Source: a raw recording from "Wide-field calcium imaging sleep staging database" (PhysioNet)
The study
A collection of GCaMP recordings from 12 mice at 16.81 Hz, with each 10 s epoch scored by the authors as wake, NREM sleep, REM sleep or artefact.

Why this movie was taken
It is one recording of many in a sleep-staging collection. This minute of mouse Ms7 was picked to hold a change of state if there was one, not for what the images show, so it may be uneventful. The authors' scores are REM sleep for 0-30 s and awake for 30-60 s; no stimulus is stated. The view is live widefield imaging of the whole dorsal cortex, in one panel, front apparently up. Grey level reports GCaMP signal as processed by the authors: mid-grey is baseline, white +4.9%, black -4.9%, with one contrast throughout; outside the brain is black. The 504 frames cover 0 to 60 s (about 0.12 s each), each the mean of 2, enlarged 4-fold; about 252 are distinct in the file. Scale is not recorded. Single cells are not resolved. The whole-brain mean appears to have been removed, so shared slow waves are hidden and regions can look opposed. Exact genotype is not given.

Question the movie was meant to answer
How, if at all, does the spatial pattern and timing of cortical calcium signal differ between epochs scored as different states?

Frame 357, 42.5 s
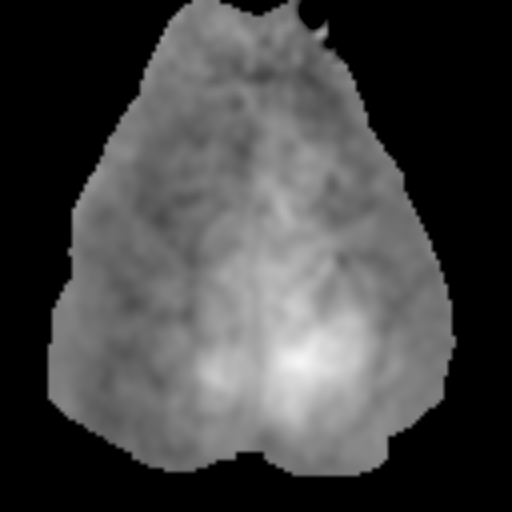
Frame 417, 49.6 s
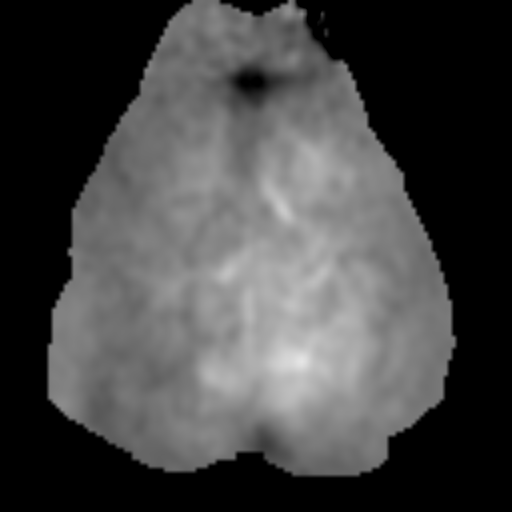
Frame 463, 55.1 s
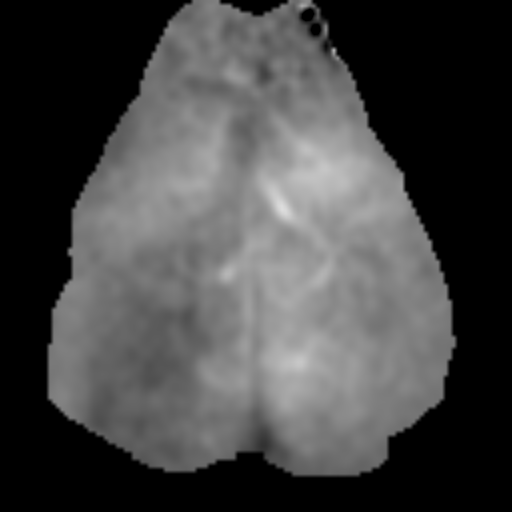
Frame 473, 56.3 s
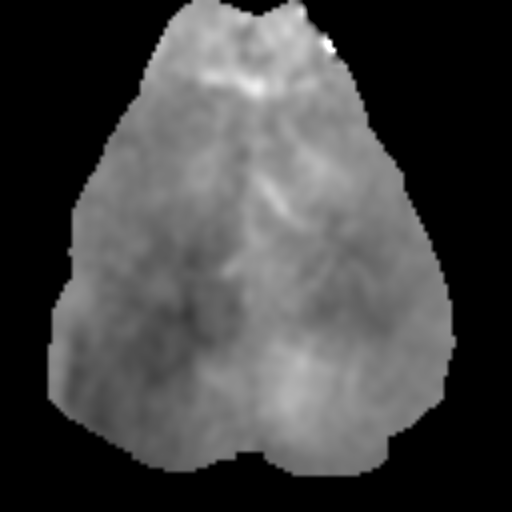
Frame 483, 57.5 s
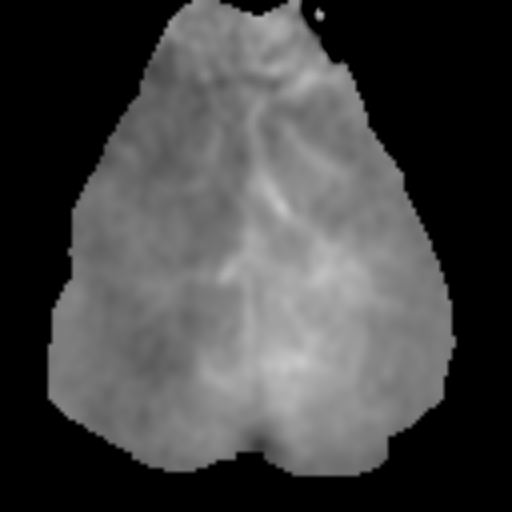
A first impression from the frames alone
Connected venous segments show opposite signal at the same time. Frames: at 49.6-51.3 s the rhinal confluence is at the display floor, and by 51.3 s the midline is also dark, while oblique lines that follow tributary veins stay bright. At 31.7 s the midline, the right branch and a short left branch were all dark. The tributaries therefore reversed polarity while the confluence kept darkening. Inference: one change in venous blood volume, or one shift in global mean, cannot give both signs. Emptied tributaries with a full sinus, different depths, vessel-wall or perivascular displacement, or local over-correction for haemoglobin (if such a correction was used) could.

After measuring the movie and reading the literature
Bright vessels near dark venous confluence: chance overlap
In one recording, surface vessels that briefly looked dark at waking slowly turned bright while the large vein junction at the front flickered dark, but the two overlap no more than chance predicts and the pattern did not repeat at the one other REM-to-wake change checked, so leftover blood and processing signal is the likeliest explanation.

What fails comes first. The striking picture, bright branches beside a dark confluence, is no more frequent than two unrelated signals would give: 11.8 s observed, 11.6 s expected after circular shifts. The reversal also failed to repeat at the only other REM-to-wake change available from this mouse, in Ms7_fc8. Raw fluorescence and reflectance, which would decide the cause, are not in the dataset given.

What is seen is still real. When mouse Ms7 went from REM sleep to wakefulness in fc2, lines shaped like surface veins became bright in right medial motor and left parietal cortex. Ms7_fc3 happens to show the same tree clearly, all dark, and served as an independent map. In 4 of 4 segments the bright line sits within a pixel of the earlier dark one. Contrast with flanking cortex moved from -0.78 to +0.72% on the right and from -0.42 to +0.89% on the left. The left is far outside a shifted-template null; the right only matches its extreme. Sideways movement explains almost none of it.

The first reader's account of the confluence does not hold. It did not keep darkening: it went to +3.2% at 33.2 s, -4.2% at 51.3 s and +4.5% at 56.4 s, while the branches rose slowly and stayed bright. The sinus was mixed in sign along its length.

I therefore read two components. The fast one makes the frontal area a mirror image of most of the cortex, as expected when the mean is held flat. The slow one is locked to vessels and probably reflects haemoglobin absorption left over or mis-corrected. The lab's published method divides by 523 nm reflectance and regresses the global signal, but its use here is inferred. I cannot tie the slow signal to a state: waking from NREM darkened the branches in fc3, brightened them in fc10 and did little in fc8. Blood volume falls quickly on waking from REM, but one rule does not cover these cases, and sleep-cycle diameter changes were not detected in venules.

The reader was right that one uniform change cannot give both signs, and named over-correction as a possibility. Opposed signs of branches and posterior sinus also occur in fc8, mostly reversed and small, which shows only that these regions need not move together. The nearest paper already masks large veins in sleep calcium movies. What is left is a caution from one recording: vessel-shaped signal can change sign within a minute, so vessels should be masked before regions are compared.

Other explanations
(1) Global-mean shift alone: rejected for branches, since a uniform offset cancels in vein minus flank; vein pixels rise (right 0.66 to 1.55, left 0.05 to 1.15, 12-21 s versus 49.6-51.4 s) while flanks hardly change (0.70 to 0.84, 0.27 to 0.27). A non-uniform gain of the shared signal over vessels is not excluded. ~10%.
(2) Lateral brain movement: template gradients explain R2<=0.003 from 43 s on, against 0.21-0.34 for the template. Axial or focus change untested. ~7%.
(3) Lines beside the dark branches: rejected.
(4) True opposed venous volume or oxygenation: untested and cannot be tested here. Chance-level coincidence, 1 of 2 REM-to-wake changes and mixed sinus sign count against it. ~5%.
(5) Perivascular or wall displacement: right proximal width 3.5 px in both polarities gives no support, but pixels are coarse. ~3%.
(6) Neural signal shaped like a vessel: ~2%; neighbouring retrosplenial cortex is bright and could add to flanks.

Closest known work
Nearest: PMC9653484 (opened, passages), cortex-wide calcium imaging across mouse sleep with global signal removed and large vessels, especially veins, masked. Same: vessels recognised as a nuisance in this kind of movie. Left as new: only a description that one vessel tree changed sign within one minute, in one recording.
PMC5648115 (opened, passages): ratiometric 523 nm correction and global regression in widefield GCaMP6. Same: probable processing. Differs: nothing on sign-reversed veins or sleep in the passages read.
PMC7758068 (opened, passages): total haemoglobin falls within seconds from REM to wake. Differs: not veins in corrected calcium.
PMC9941497 (opened, passages): arteries dilate in REM and constrict on waking; not detected in venules, which counts against vein diameter.
PMC12119086 (opened, passages): blood occlusion gives GFP changes of both signs. Differs: not a branch/sinus comparison.

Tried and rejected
Coincidence test by circular shift: at chance. Repeat at a second REM-to-wake change: failed. 'Less blood on waking = brighter vein': contradicted. Lateral-motion model: no support. 'Beside, not on': rejected. Positive control: the same ROIs recover the plainly visible dark tree in fc3 (38.0 s same sign, 1.2 s opposed). Caution: fast ROI correlations in a check use vein minus flank and the a check map uses pixel values, in which branches follow cortex (r -0.53 to -0.74 with confluence) and not the confluence; the two are not interchangeable.
Could handling of the data have made it? Mean subtraction can make the confluence look dark; it cannot make vein-minus-flank contrast. Averaging of 2 frames and 4-fold enlargement cannot make a 20 s vessel-shaped ramp. The authors' upstream correction could have, and this cannot be checked. The minute was picked to hold a state change, so one striking excerpt is not a rate. Ten literature searches found no report of this opposition; that is weak evidence of absence.

